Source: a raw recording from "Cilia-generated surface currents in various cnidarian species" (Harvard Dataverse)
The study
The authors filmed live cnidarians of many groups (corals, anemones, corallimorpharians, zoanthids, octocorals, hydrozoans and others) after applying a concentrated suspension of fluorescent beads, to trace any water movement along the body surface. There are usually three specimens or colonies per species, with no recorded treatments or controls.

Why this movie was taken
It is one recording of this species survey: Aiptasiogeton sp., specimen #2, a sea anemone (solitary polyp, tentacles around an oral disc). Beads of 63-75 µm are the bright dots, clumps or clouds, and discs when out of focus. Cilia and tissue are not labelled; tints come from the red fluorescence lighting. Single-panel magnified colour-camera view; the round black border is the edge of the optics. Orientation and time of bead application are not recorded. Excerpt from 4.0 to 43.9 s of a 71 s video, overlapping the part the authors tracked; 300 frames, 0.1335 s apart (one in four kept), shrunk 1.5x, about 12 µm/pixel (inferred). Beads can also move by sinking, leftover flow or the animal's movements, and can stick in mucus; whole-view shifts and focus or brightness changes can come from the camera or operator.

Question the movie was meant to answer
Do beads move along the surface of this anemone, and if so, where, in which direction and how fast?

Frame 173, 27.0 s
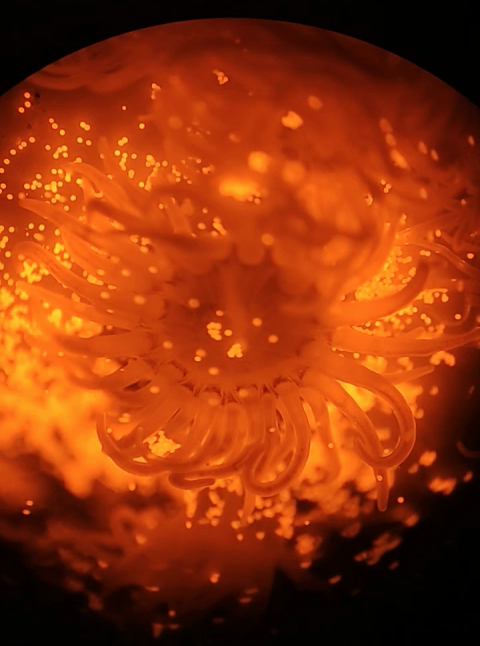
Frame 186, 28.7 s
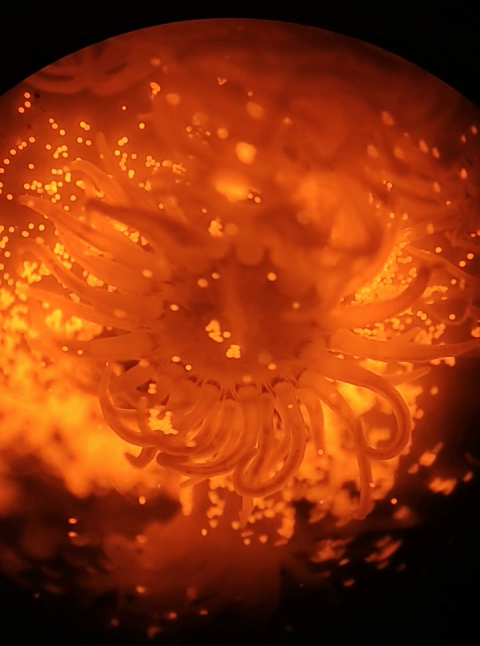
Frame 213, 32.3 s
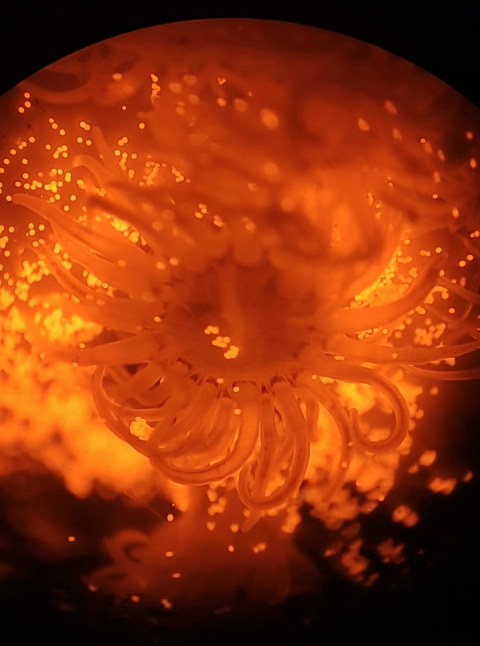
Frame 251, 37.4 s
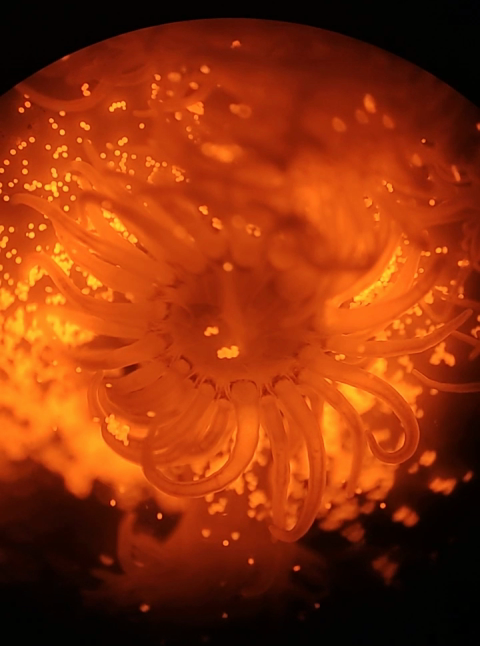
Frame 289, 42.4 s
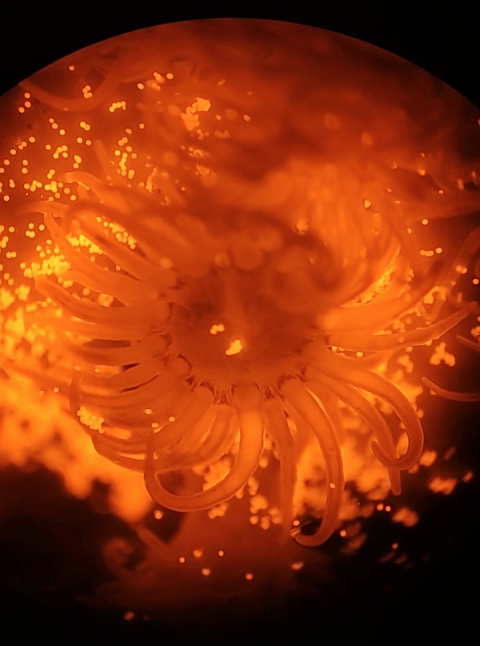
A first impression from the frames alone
Free beads arrive over the crown, hover or turn near the disc margin, then leave outward: a possible small recirculating cell above the disc edge. Seen: from about 26 s several soft-edged beads move inward over the tentacles, slow near the margin, sharpen and go back out. One bead stays almost in place over the near tentacles for about 4-5 s (34.7-39.2 s). Another reaches its innermost point at about 41 s and is sliding back outward by 42.4-43.9 s, so the turning lasts to the end of the excerpt. Known: ciliary vortices occur at coral surfaces. Inference: an outward epidermal layer lies under an inward return flow, with a stagnation zone at the margin. This would both renew water over the disc and bring rejected particles back. Alternatives are sinking through sheared residual flow, or stirring by tentacles. Depth is inferred from focus only.

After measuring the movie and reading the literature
Beads drift in above, ride out below
In one film of one sea anemone, beads drift in over the tentacles mostly from one side, turn near the edge of the mouth disc and leave in sharper focus, which suggests that water near the skin and water higher up move in opposite directions there.

The observation holds in this movie. Free beads come in over the tentacles, turn near the disc margin and leave: 41 tracks turn from inward to outward and 2 the other way, and shifting the assumed centre changes little. Clear turns begin at about 15 s, earlier than first reported.

Direction goes with focus in most tracks. Of 38 measurable turns, 33 leave sharper and 5 do not; in the 22 clearest, beads enter as soft discs at about 200 µm/s and leave as sharp dots at about 380 µm/s. They can be followed by eye, ending in a glide along a tentacle. At the same place and time, sharp beads move more outward than soft ones in 41 of 61 cells, by a small median difference. Tissue beside the turns is nearly still in most cases, so strokes and camera drift are not the main cause. The reader's 'hovering' bead and the bead turning at 41 s are one bead, and it shows little focus change.

The explanation needs three tests that this archive cannot supply: depth, still water and arrested cilia. The replication test could be run and came out against generality: 0 of 3 other movies show the pattern, although specimen 3 had as many inward tracks.

I therefore keep a narrow claim. In this recording there are probably two opposed layers on the left and lower-left of the crown: an outward surface flow, probably ciliary, and water above moving the other way. 'Above' is inferred from blur in a two-dimensional view. Sharpening is fastest at the turn, which hints at local descent, but beads that turn are selected for reaching the lower layer, so simple sinking remains possible.

A recirculating cell is not shown. No rising limb or finished loop was found, though the excerpt could cut off long loops. In 21 of 22 clear turns the bead enters heading right or right-and-up, and other sectors lack matching inflow. A leftover or vessel-scale current over ciliary outflow is the more likely source. Inflow strengthened and then weakened after frame 250 on few tracks, so timing does not settle it.

The likely source paper reports inward and outward surface transport together and groups Aiptasiogeton under currents toward the mouth. Opposed-limb ciliary vortices are known in corals. What is left as new is small: one anemone in which beads reverse from inward to outward as they come into focus, a reason to separate heights before reading 2D tracks as surface currents.

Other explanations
1. Residual or vessel current over ciliary outflow (about 60%). For: one-sided entry; moving beads beyond the lower crown also drift right, mean vx 76-87 µm/s after frame 100; no repeat. Late inflow weakens: median inward speed of soft left beads is 201 (frames 150-199), 182 (200-249), 74 µm/s (250-299), the last two with 7 tracks each. Against: those outer beads drift down-screen while inflow drifts up, and inflow first strengthened (56 to 201 µm/s); entry speed of clear turns rises with turn time (rho 0.60, n=22).
2. Steady sinking through shear as the only vertical motion (about 40%; compatible with either current source). For: soft moving beads sharpen overall, 47 of 75. Against: sharpening is about five times faster at the turn than before. This is weak, since turning itself selects beads reaching the lower layer.
3. Tentacle strokes (about 5%; up to 2 of 22 clear turns per leg).
4. Camera drift, refocus or linking errors (<3%): cannot give opposite motion at one place, 41:2 asymmetry and turns seen by eye.
5. Blur misread over bright background: can change focus values, not the turns.

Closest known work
Nearest: PMC13111671 (opened in part): same genus and probably these recordings; inward and outward surface currents reported together. Left as new: single beads reversing from inward to outward while sharpening, i.e. a possible height separation, in one movie.
PMC13319206 (passages opened): ciliary vortices at black-coral polyps, faster near ciliated tissue; comparable vortices noted in at least five scleractinian species. Same: near-surface flow with turning flow beside it. Differs: corals, PIV-resolved vortices.
PMC7200650 (passages opened): Porites vortices of 200-500 µm with up and down limbs, absent with arrested cilia. Differs: coral, closed vortices, arrest control.
PMC12377810 (search abstract only): incoming flow balances ejected flow in pulsating corals; driven by pulsation.

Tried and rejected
Results against or weakening the reading:
- Regional averages barely separate soft from sharp beads; in frames 100-300 on the left, sigma against radial speed gives rho only -0.24.
- 20 of 61 cells go the other way; 5 of 38 turns do not sharpen; the reader's example bead shows no marked focus change.
- Rising limb sought through out-in turns: 2, against 41.
- Late inflow weakens after frame 250.
- Other movies: 0 of 3 repeat; specimen 3 RFP shows the opposite excess.
- Tissue moves with the bead in up to 2 of 22 per leg.
Rejected as main cause: camera drift and strokes. No vertical speed calculated: blur is uncalibrated. Projection: the view is a 2D projection, so 'above' and 'below' rest on focus. Excerpting: tracks are cut at the excerpt ends, so loops longer than the excerpt would be missed. No averaging is involved in the turns.

